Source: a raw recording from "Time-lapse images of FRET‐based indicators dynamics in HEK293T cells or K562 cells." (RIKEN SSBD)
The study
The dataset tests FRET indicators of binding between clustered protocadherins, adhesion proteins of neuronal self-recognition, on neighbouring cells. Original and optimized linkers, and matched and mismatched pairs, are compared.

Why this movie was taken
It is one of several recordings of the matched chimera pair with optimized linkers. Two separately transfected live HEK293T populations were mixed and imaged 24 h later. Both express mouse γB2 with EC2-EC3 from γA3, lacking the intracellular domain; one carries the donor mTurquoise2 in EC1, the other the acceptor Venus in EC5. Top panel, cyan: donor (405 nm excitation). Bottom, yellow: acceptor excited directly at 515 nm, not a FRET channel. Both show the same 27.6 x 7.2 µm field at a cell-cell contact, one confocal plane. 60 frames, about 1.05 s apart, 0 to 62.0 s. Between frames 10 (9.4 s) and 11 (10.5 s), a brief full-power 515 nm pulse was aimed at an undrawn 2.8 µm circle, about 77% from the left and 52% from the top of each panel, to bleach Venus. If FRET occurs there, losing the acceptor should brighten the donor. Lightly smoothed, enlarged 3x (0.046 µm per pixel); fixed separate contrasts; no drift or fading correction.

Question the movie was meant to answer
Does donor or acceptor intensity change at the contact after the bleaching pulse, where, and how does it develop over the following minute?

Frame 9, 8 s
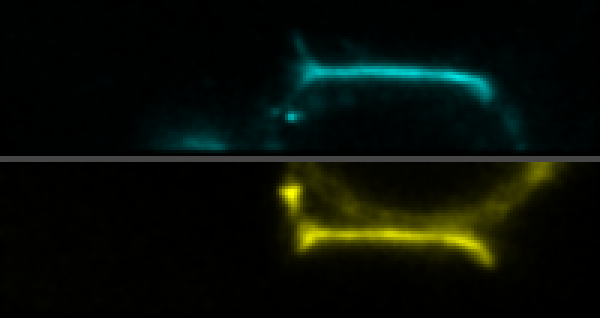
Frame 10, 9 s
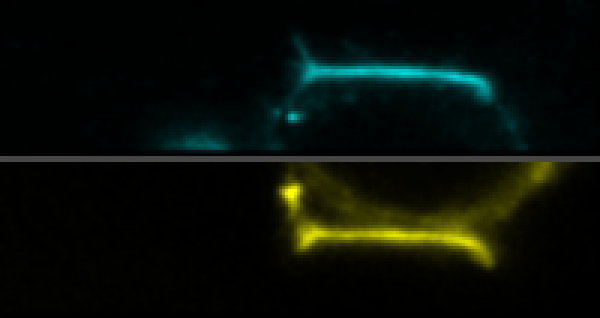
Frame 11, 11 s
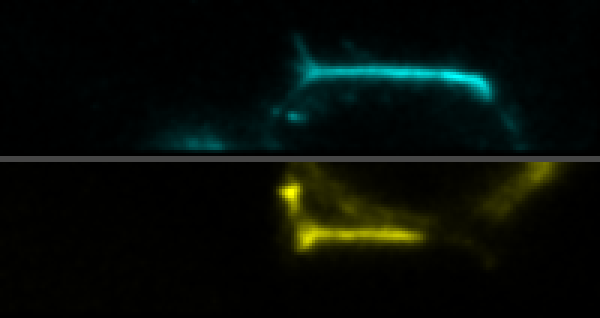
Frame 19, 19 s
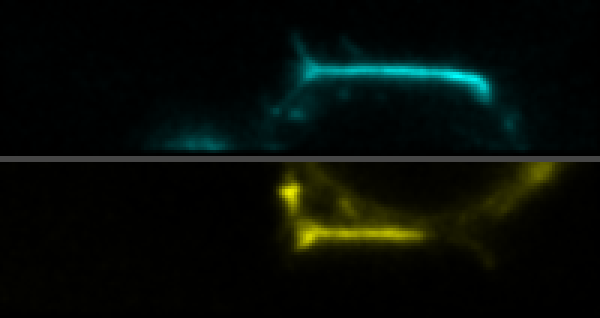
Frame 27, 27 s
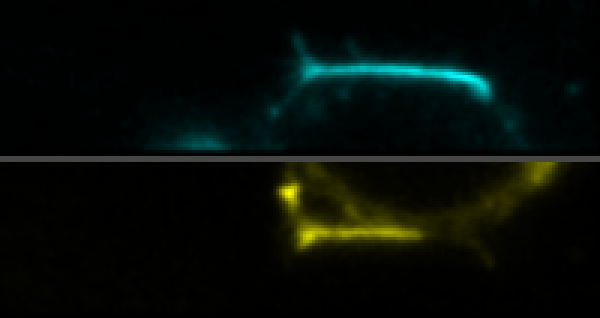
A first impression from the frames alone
A transient donor process about 1 µm long shares its shape and lifetime with a Venus strand. Frames: a donor-labelled process rises from the contact toward the Venus cell before the pulse (about 4-9 s). It looks like a low arch around 16-17 s, then a straighter oblique strand around 19-24 s. A sharper Venus strand lies at the matching position over the same period, and both fade together by about 35 s. Knowledge: the two constructs are in different cells, so a shared outline needs apposed membranes or transferred membrane. Inference: the Venus cell may wrap a donor protrusion through matched trans binding, or may be pulling in a piece of adhered donor membrane. Because it starts before the pulse, the pulse did not trigger it. An intercellular side adhesion that forms and disappears within half a minute contrasts with the frozen main contact.

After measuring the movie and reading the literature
Two neighbouring cells share one brief membrane strand
In one of six movies examined, a thin strand about a micrometre long beside an adhesive contact carried the adhesion protein of both cells, changed shape together in both colours, and faded from view after about half a minute.

What is missing comes first. No z-stack, membrane marker or bleaching of the strand exists, so its third dimension, its number of membranes and protocadherin binding on it are untested. It was seen once, in 1 of 6 movies: none in three further matched or two mismatched movies.

In that one movie the observation is solid. A faint oblique strand reaches about 1.2-1.5 µm from the contact midline into the Venus-cell side. Donor shows it from frame 4 to 32, about 3 to 33 s, with weak returns later. Its signal is 10-30 levels above a late noise of 1.4. Venus occupies the same pixels: correlation is 0.74-0.94 in frames 11-32, is lost within a few pixels of shift, and averages zero once the strand has gone. Frame-to-frame changes correlate at the same frame (0.30 ± 0.04, 18 frames), but not one frame later, not in late frames and not at other positions. Bleed-through is excluded by saturated Venus without donor and bright donor without Venus. Before the pulse the shared motion is not established, so the first reader's start is right for donor but early for the pair.

Because the two proteins were made in different cells, the best reading is a fold or protrusion of the two adhered membranes on the Venus-cell side. This is inference. The main rival is a lasting ridge of the contact passing through focus. Fitted contact width and amplitude stayed almost constant, which favours real change in the plane, but a neighbouring filament brightened over the same period (r = 0.65), the pinhole was wide, and the strand shortened only partly before fading. I put the fold that forms and goes at about 62% and the ridge at 25%.

Membrane transfer is less likely: no double-labelled spot was detected away from the strand in frames 29-60, by a detector that found the strand in 18 of 18 earlier frames. A vesicle leaving the plane would be missed. The strand began before the pulse, so the pulse did not start it; its growth afterwards may or may not be related.

The source paper does not describe such structures. The nearest work I opened describes dynamic, roughly 800 nm membrane folds at epithelial junctions; VE-cadherin can also be carried into the neighbour. What remains new is narrow: one two-colour example with a protocadherin lacking its intracellular domain. A fast z-stack with a membrane marker, and acceptor bleaching on the strand, would decide it.

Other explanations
1. A longer-lived oblique two-membrane ridge moving through focus: ~25%. For: one plane, 300 µm pinhole, corner filament co-brightens (r = 0.65), the strand fades partly in place and flickers back. A crude contact-width measure also followed the strand (r = -0.84). Against: that measure includes the tails; a Gaussian fit gives only -0.28 (detrended -0.45 beside the strand, over a range of 0.07 px). Not excluded. Under this rival only 'transient' fails; the shared strand stands.
2. Attempted trans-endocytosis or membrane transfer: ~7%. No detached double-labelled spot in the plane; one leaving the plane would be missed.
3. Donor filopodium overlying unrelated internal Venus membrane: ~5%. For: diffuse Venus lies there and the pre-pulse match is weak. Against: zero-lag shared changes with null controls.
4. Bleed-through, registration or contact jitter: <1%.
Trigger: the donor feature precedes the pulse (frame 4), so the pulse did not start it; its enlargement after frame 11 could be coincidence or an effect of the pulse.

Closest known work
Nearest opened: PMC10173786 (passages read): MDCK adherens junctions carry dynamic lamellipodia-like membrane folds ~80 nm thick, ~800 nm long, ~850 nm wide. Same: size and dynamics at a cell-cell adhesion. Differs: E-cadherin epithelium, electron microscopy and actin imaging. It cites Li et al. 2020/2021 on interdigitated actin protrusions (not opened).
PMC3946293 (passages read): VE-cadherin trans-endocytosis in two-colour co-culture. Same: adhesion protein enters the neighbour. Differs: detached vesicles.
PMC8110786 (passages searched): cites Hayer 2016, engulfed cadherin fingers (reference only; not opened).
PMC5557494 (abstract only): cross-over endocytosis of claudins.
PMC10544333 (passages read): γA3 stub endosomal trafficking.
PMC8593154 (opened): source paper, not described.
Left as new: a two-colour view of one such strand at a contact of protocadherins lacking the intracellular domain, with co-varying shape at 1 s intervals.

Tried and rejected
Rejected: bleed-through both ways; misregistration, drift, repeated frames; chance overlap; common contact jitter as the source of shared motion, since other columns and late frames give about 0.
Went against the reading: corner filament r = 0.65 and crude width r = -0.84 (the latter not reproduced by fits); partial shortening and weak returns after frame 32; pre-pulse change correlation 0.02-0.13; raw patterns stay correlated 0.6-0.8 at 1-9 frames' lag, so that test is uninformative; 0 of 5 repeats.
Not usable: Venus/donor ratio (0.6-2.0 on the strand, 0.87-1.15 at the contact) depends on subtracting internal Venus and is not evidence for pairing.
Processing: light smoothing and late-frame subtraction could raise correlations, but the same processing gives about 0 in controls. The strand is visible without subtraction. There is no projection or time averaging in the movie; the single-plane excerpt could create apparent appearance and loss.

